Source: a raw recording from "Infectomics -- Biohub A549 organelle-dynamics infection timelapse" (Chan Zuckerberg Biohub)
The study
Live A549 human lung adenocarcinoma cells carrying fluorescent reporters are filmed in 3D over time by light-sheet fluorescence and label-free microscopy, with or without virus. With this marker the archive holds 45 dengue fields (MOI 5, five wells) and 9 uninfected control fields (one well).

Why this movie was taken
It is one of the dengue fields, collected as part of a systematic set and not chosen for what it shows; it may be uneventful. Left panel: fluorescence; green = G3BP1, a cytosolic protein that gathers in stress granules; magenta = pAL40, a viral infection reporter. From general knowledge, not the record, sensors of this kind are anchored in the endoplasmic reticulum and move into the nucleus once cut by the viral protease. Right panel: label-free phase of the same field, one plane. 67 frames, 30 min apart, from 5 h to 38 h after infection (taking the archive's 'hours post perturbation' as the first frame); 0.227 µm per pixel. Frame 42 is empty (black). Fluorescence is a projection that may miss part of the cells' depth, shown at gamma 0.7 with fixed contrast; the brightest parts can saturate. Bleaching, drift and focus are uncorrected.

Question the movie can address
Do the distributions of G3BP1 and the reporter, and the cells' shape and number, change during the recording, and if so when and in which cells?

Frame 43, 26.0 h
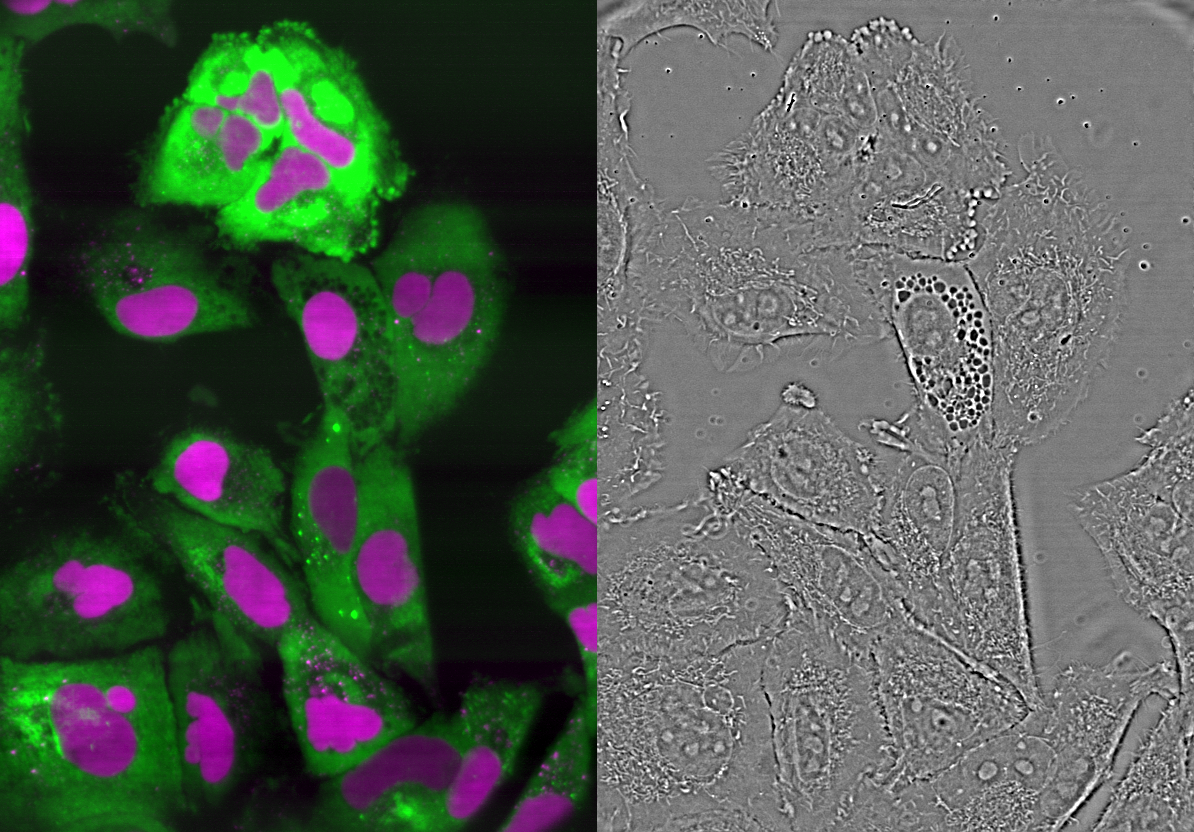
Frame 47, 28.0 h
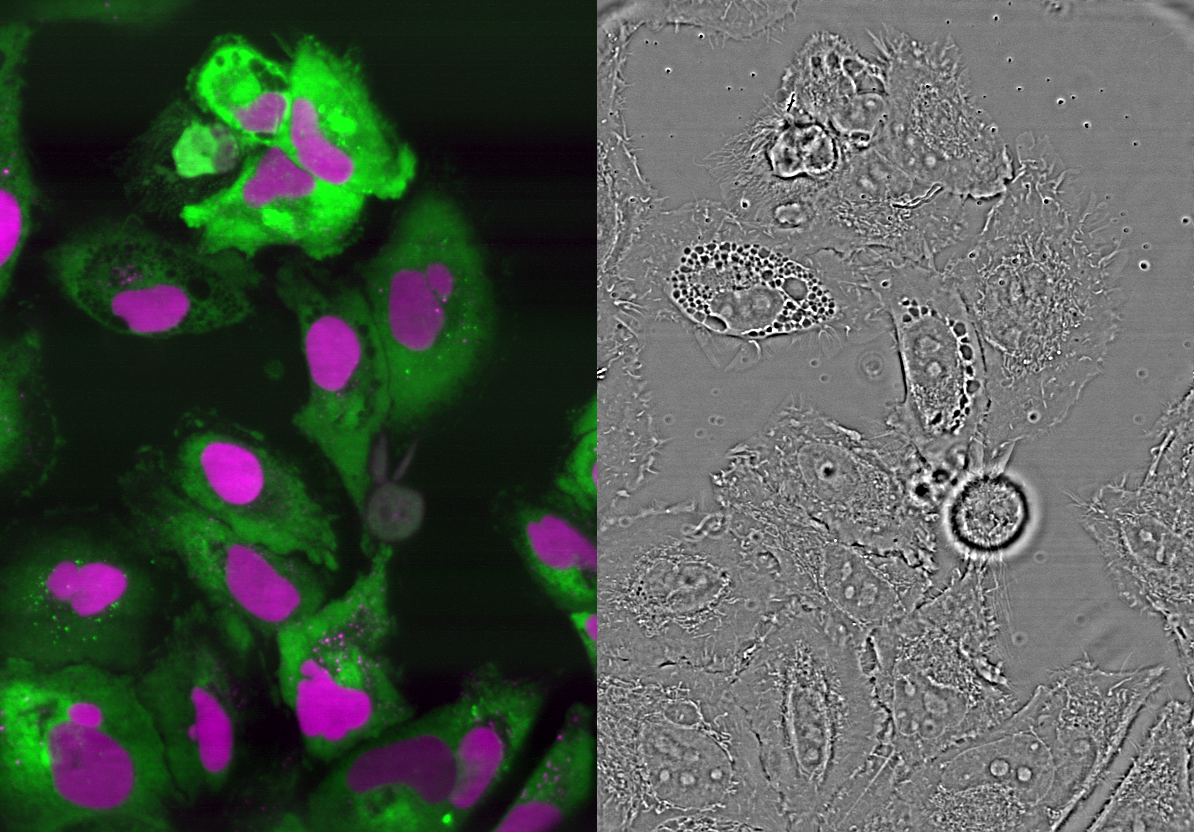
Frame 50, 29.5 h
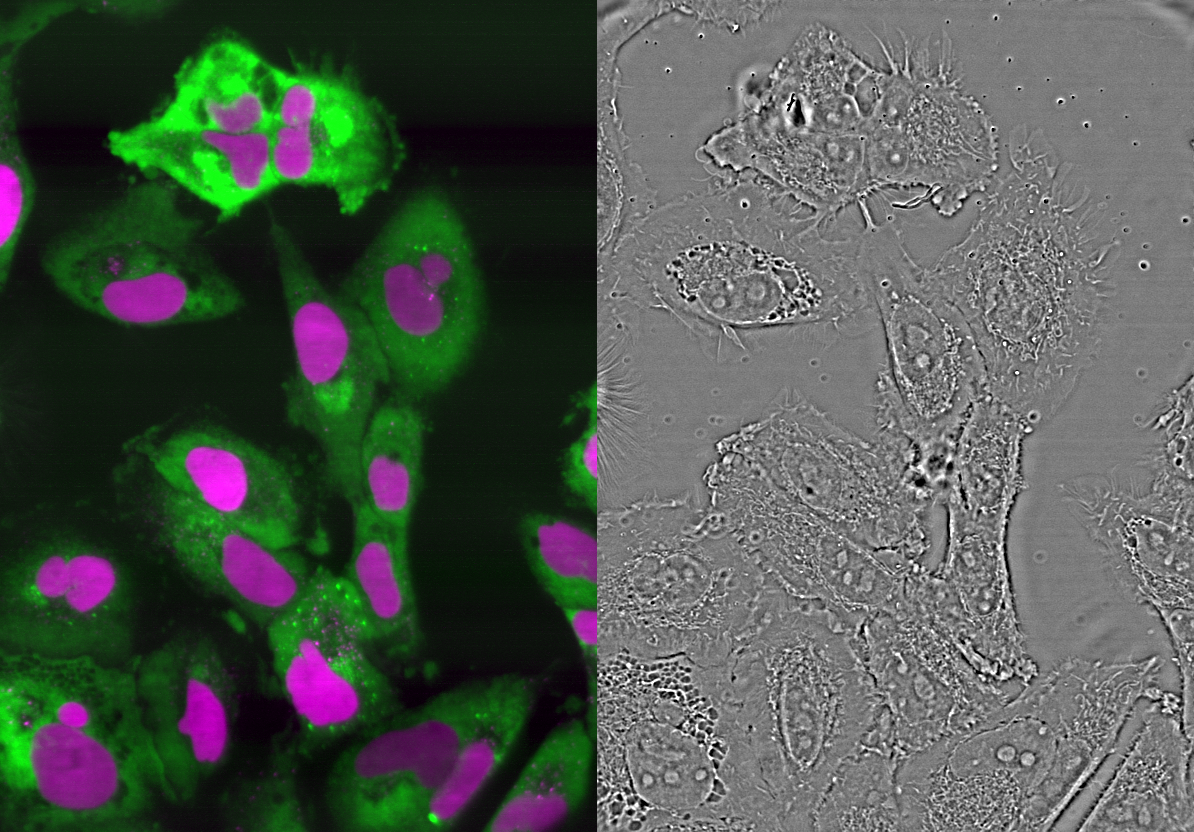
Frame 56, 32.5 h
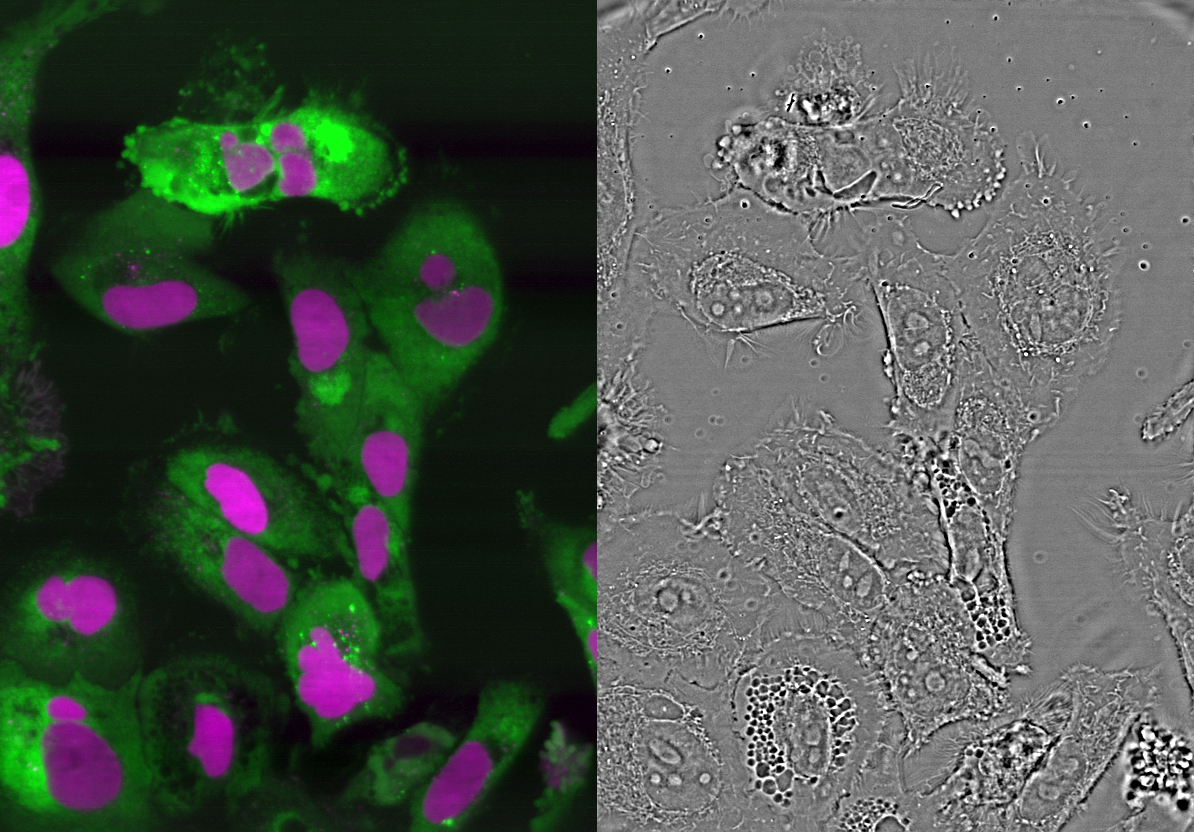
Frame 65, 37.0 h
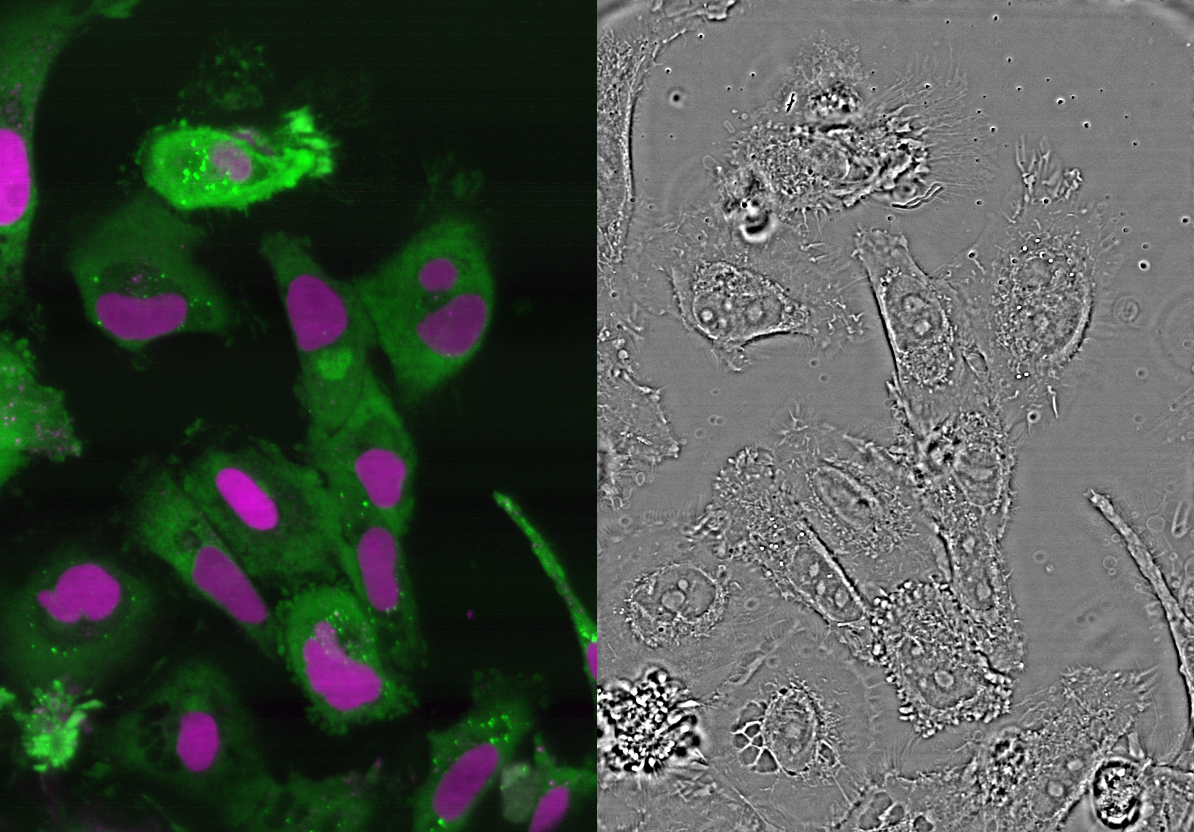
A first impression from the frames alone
Foamy vacuolation reverses, with slow coarsening in some later cells. Seen: the first cell fills with small, rather uniform compartments by 26.0 h and nearly clears by 28.5 h. In the lower right-hand daughter and the narrow-nucleus cell, vacuoles become fewer and larger, persisting for hours and clearing only late. Others clear quickly, so slowing is not universal. Several cells show G3BP1 foci after clearing. Known: flaviviruses remodel ER, and Zika can induce ER-derived vacuoles. Clearing in surviving cells is the unusual feature. Inference: early vacuoles may be resorbed individually while later ones fuse because fission, fluid export or membrane retrieval is impaired. Single-plane phase can hide residual vacuoles.

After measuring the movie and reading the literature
Dengue-infected cells foam up, then mostly clear
In dengue-infected cultures of lung cells, 11 foaming cells were followed and in 10 of them the watery bubbles were largely gone two to seven hours later, yet 3 of those 10 cells then collapsed; no foaming was seen by eye in two uninfected fields.

First, what is missing. There is no organelle marker, no z-stack, no vehicle or disturbed control, and controls come from one well. Cause and compartment are untested.

What is seen: in dengue-infected A549 cultures some cells fill with compartments that are darker than cytosol, bright-rimmed and free of G3BP1, then largely empty. I followed 11 such cells, chosen for conspicuous foam: 10 largely cleared (main 7 of 7, B2 2 of 2, A3 1 of 2). Of the 10, 7 were attached when last seen and 3 collapsed later; the eleventh died foamy. Clearing is thus not rescue.

Onset is fast. The large cell rises from 11 to 32 detected compartments between frames 49 and 50; the first cell from 6 to 46 across blank frame 42. Clearing takes about 2-3.5 h in five main cells and 5-7 h in two. In the first cell and sister, nucleoli and mitochondria stay sharp afterwards and G3BP1 holes vanish too, so leaving the plane is unlikely to be the whole story. Small residual compartments are possible: the first cell's later counts, 8-19, exceed its earlier 0-6. The segmenters do not show clearing in the two daughters, where I rely on the eye.

Coarsening is visible in two slow cells but measured weakly in one analysis and not in another. Three faster cells also enlarge, and the late lobed cell clears in about 2 h. The proposed early-versus-late mechanism is not supported. Foci of G3BP1 follow clearing in two cells but precede foam in one of them.

Foam appears in 4 of 4 dengue movies and 0 of 2 control movies by eye. Strict cluster scores agree overall, but A2's first episode lies within the control range, and a looser score overlaps with controls.

The strongest caution is timing. First foam at frames 42-44 in all four dengue movies directly follows a 63-67 px shift in all six movies. A plate-wide disturbance may have triggered the first wave in infected cells. Controls shifted without foaming, and later onsets at frames 50-58 need another trigger.

The best reading is acute, largely reversible swelling of an internal compartment, probably infection-linked; ER and endo-lysosomes both remain open. The nearest paper opened, PMC6971992, reviews ER-derived Zika vacuoles that end in death; PMC11581322 reports transient vacuoles with another virus. What is left as new is clearing in dengue cultures, within a search limited to open papers.

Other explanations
1. Plate disturbance (osmotic, temperature or medium) acting on infection-weakened cells. For: timing of the first wave in 4 of 4 dengue movies. Against: both controls shifted without foam; later onsets at frames 50, 52-53 and 57 (main) and about 58 (A3). As trigger of the first wave about 40%; without infection about 7%. Its nature is unknown.
2. Endo-lysosome or macropinosome swelling. For: transient viral vacuoles in PMC11581322 are endo-lysosomal. Against: nothing direct. About 35%.
3. Mitochondrial swelling. Against: thread-like mitochondria remain beside the first small vacuoles. About 5%.
4. Lipid droplets. Against: darker than cytosol in phase while dense nucleoli are bright. Under 3%.
5. Vacuoles merely leaving the plane. Against: sharp nucleoli and mitochondria after clearing in the first cell and sister; G3BP1 holes vanish too. Residual small vacuoles remain possible. About 7% as main cause.
6. Death programme (paraptosis-like). For: 3 of 10 cleared cells collapse later and 1 of 11 dies foamy. Against: 7 of 11 remained attached when last seen, though follow-up ends at frame 67. About 25% as the general rule.

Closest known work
Nearest opened: PMC6971992, a review citing Monel et al. 2017 (original not opened): Zika-infected cells form extensive ER-derived vacuoles ending in paraptosis-like death. Same: flavivirus, massive vacuoles, time-lapse. Differs: Zika, death; clearing not mentioned in the passages read. LEFT AS NEW: foam in dengue wells that largely clears in 10 of 11 followed cells, 7 of them attached when last seen.
PMC11581322 (opened): BK polyomavirus causes transient vacuoles in kidney cells, mostly gone by 36-48 h without apparent harm. Same: reversible viral vacuolation, live. Differs: endo-lysosomal, entry-driven, DNA virus, slower.
PMC9555206 (opened): vacuoles in Zika-infected neural progenitors, more at 72 h; no reversal in the passages read.
PMC9640912 (opened): live dengue protease reporter and ER expansion over 20 h; no vacuoles in the passages read, and it ends before the foam seen here.
PMC8121593 (abstract only): dengue vacuoles in monocytic blood cells.
PMC6733880 (abstract only): hypotonic swelling of ER, Golgi and mitochondria is reversible; supports the disturbance rival.

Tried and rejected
A strict counter finds foam but misses many members; its clustered count reaches 10 in a control (frame 48) and only 9 in A2 at frame 43, so A2's first foam is not separated from controls by it. The looser version also picks up mitochondrial texture. A check returned a picture and no numbers, so it was rewritten. A check's clustered score is not specific (controls up to 71) and I do not use it as support. Fixed boxes admit neighbours: the large cell's late rise at frames 63-67 is its blebbing corpse. Phase-panel correlation showed no shift in controls; the fluorescence panel shows that they shifted too, probably because fixed dust locked the former.
IMAGING: phase is one plane, so vacuole number and size can change as cells change height; this could produce part of the coarsening. The fluorescence projection tends to fill holes, so it is unlikely to invent them but can hide residual ones. Frames are 30 min apart and frame 42 of the main movie is blank, so the first cell's onset is known only to within 1 h. Movies are reduced in size and the fields are excerpts; cells were picked for conspicuous foam. Averaging in time is not described in the record.

